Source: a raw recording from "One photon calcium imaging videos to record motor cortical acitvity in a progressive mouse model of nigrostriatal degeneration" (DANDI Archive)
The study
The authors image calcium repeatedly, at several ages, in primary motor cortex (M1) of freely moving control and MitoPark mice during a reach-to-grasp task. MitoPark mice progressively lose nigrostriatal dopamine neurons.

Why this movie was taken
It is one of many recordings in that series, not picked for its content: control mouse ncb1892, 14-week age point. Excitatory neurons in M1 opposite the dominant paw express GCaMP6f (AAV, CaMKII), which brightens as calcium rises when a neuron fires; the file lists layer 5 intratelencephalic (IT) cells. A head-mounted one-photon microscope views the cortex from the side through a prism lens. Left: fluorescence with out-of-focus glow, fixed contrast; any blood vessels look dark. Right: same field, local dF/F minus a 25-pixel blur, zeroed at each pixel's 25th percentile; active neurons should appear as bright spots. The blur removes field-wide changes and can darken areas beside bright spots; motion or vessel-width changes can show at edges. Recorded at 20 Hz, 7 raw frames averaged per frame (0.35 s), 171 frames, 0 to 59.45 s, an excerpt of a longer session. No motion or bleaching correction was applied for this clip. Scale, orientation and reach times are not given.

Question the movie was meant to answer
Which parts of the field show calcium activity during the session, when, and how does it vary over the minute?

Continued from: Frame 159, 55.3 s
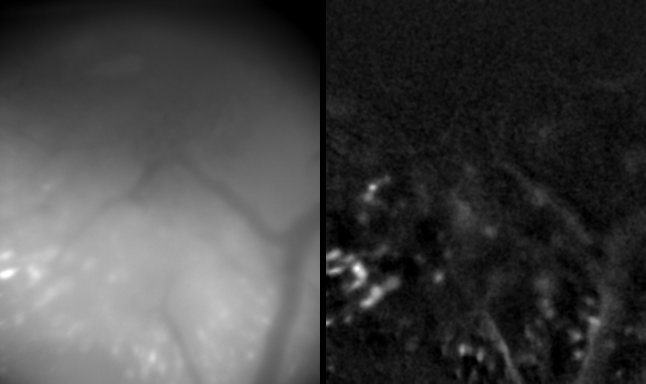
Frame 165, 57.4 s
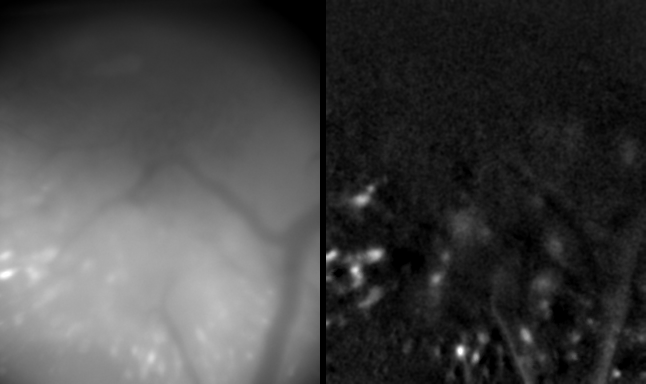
Firing is being handed on within the first cluster while activity toward the thick vessel partly returns. A small cell above the forked source gains calcium from 55.6 s and is among the brightest by 57.0 s, probably through repeated spiking. The forked source holds, then dims slightly. The rod's inner lobe fades ahead of its outer body, which further favours neighbouring cells. The outer pair also separates: its outer member re-brightens from 56.7 s as the other weakens, so these are probably two independently driven neurons.

Across the lower thin vessel, a cell rises from 55.6 s, peaks near 56.3 s and declines, while a compact soma on the near side roughly doubles its signal by 57.4 s and becomes one of the brightest in the field. Vessel-edge signal is weak for most of this time, supporting real firing. Soft patches in the vessel-side group strengthen by 56.3 s, probably deeper cells or neuropil, as wall-side cells dim. The lower inward soma persists and gains a faint neighbour by 57.0 s, but edges returning at 57.4 s make its last brightening less certain.

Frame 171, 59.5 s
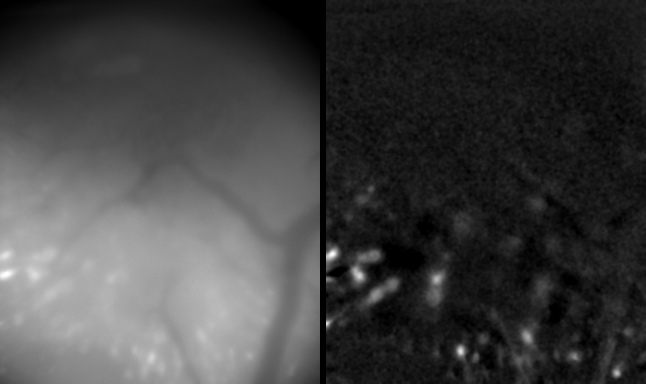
Firing thins out above the first cluster but persists in that cluster, in the inward cells and beside the lower thin vessel. The outer pair above the cluster loses calcium steadily and is faint by 59.5 s, so the re-brightening of its outer member was brief. The small cell above the forked source also dims, while the forked signal shrinks to a compact, active soma. The rod strengthens from 58.4 s, and its inner lobe returns by 58.8–59.1 s. That lobe faded first and returns last, as a dendrite following its soma might, so my two-cell reading remains unsettled.

Below the lower inward soma, a haze becomes a soma-sized neighbour by 58.4 s and holds, while the small one above fades. Vessel edges appear at 58.4–58.8 s, but these changes persist at the steadier 59.1 s, supporting real firing.

The glow between the areas and the soft vessel-side patches weaken, but the bright soma beside the lower thin vessel and the cell across from it stay active, and one across the thick vessel brightens at the end. Across the minute, activity recurs in the same two areas through changing subsets; without reach times, its link to movement stays open.

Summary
Excitatory neurons in M1 take in calcium when they spike, and GCaMP6f reports this as brightening that outlasts each spike. Over the minute, activity recurred in two areas, a first cluster with the cells above it and a group near the thick vessel, with scattered cells between them. Activity was moderate at 0 s, fell by 3.5 s, then passed among small subsets until about 11 s. A second, broader wave began at 11.9 s, overlapped in both areas through about 27 s (22.4 s shows it, with vessel motion), and wound down by 30.4 s, except for one intense vessel-side soma. Smaller subsets were active around 33–41 s. Both areas built up together at about 42–47 s, before calcium became most intense in an outer pair above the cluster and a source at its outermost edge, which peaked near 49–50 s. Firing then moved among neighbours, and at 59.5 s persisted in the first cluster, inward cells and cells beside the lower thin vessel. Signals lasting several seconds suggest repeated spiking, though decay is slow in this clip (typically 1–2 s to halve). Shared drive is possible but not shown: about 60 spots are no more correlated, near or far, than time-shifted copies.

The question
The movie answers this partly. Where and when are fairly clear: soma-sized calcium signals recur in the first cluster and the vessel-side group, with fewer cells between them and beside the lower thin vessel. Steadier frames at 12.6, 19.6, 41.3, 48.6 and 59.1 s show this best. Activity varies as overlapping waves and local handovers, not one synchronous burst. Tissue beyond the branching vessels shows only diffuse patches, some lasting about 1–4 s and some 7–9 s, and its dimness prevents calling the rest silent. Tissue shifts stay under one pixel, but vessel-edge frames such as 22.4 and 35.0 s make nearby spots uncertain. Blur subtraction hides field-wide changes: raw brightness swings by up to about 4%, in vessels and dim tissue too, so probably not mainly calcium. The percentile baseline can hide constantly active cells, and the brightest cells exceed the display range. Without reach times, links to behaviour remain unanswered.

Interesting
1. Neighbouring neurons take over from one another within seconds, for example at 15–17 and 50–54 s. This could reflect ordered ensembles or independent firing. I am fairly sure of the turnover; nearby spots show no more correlation or opposition than shifted copies, so one minute gives no evidence of order, though blur subtraction removes some shared signal. Motion-corrected single-cell traces, aligned to reaches across the session, would test it.

2. Diffuse patches in the dim tissue beyond the branches appear at about 3.5–10, 12.6, 28–37, 45.8 and 53.9 s, at three places; one recurs three times. They could be dendrites or axons of the active cells, or deeper somata. Moderate confidence that they are neural, low on source. Histology locating cortical layers, two-photon imaging and correlation with somatic traces would help.

3. Vessels darken and look about 3–4% wider at 45.8–46.9 s, as both areas build up, then recover over about 1.5 s. Activity-driven widening is possible, but the tissue shifts slightly at the same time, and similar darkening at 22.4–22.8 s came with rocking; brighter neuropil alone is unlikely because quieter tissue dims too. Confidence is low. Vessel diameter measured after motion correction, alongside a calcium-independent fluorophore, across many such events would separate these.

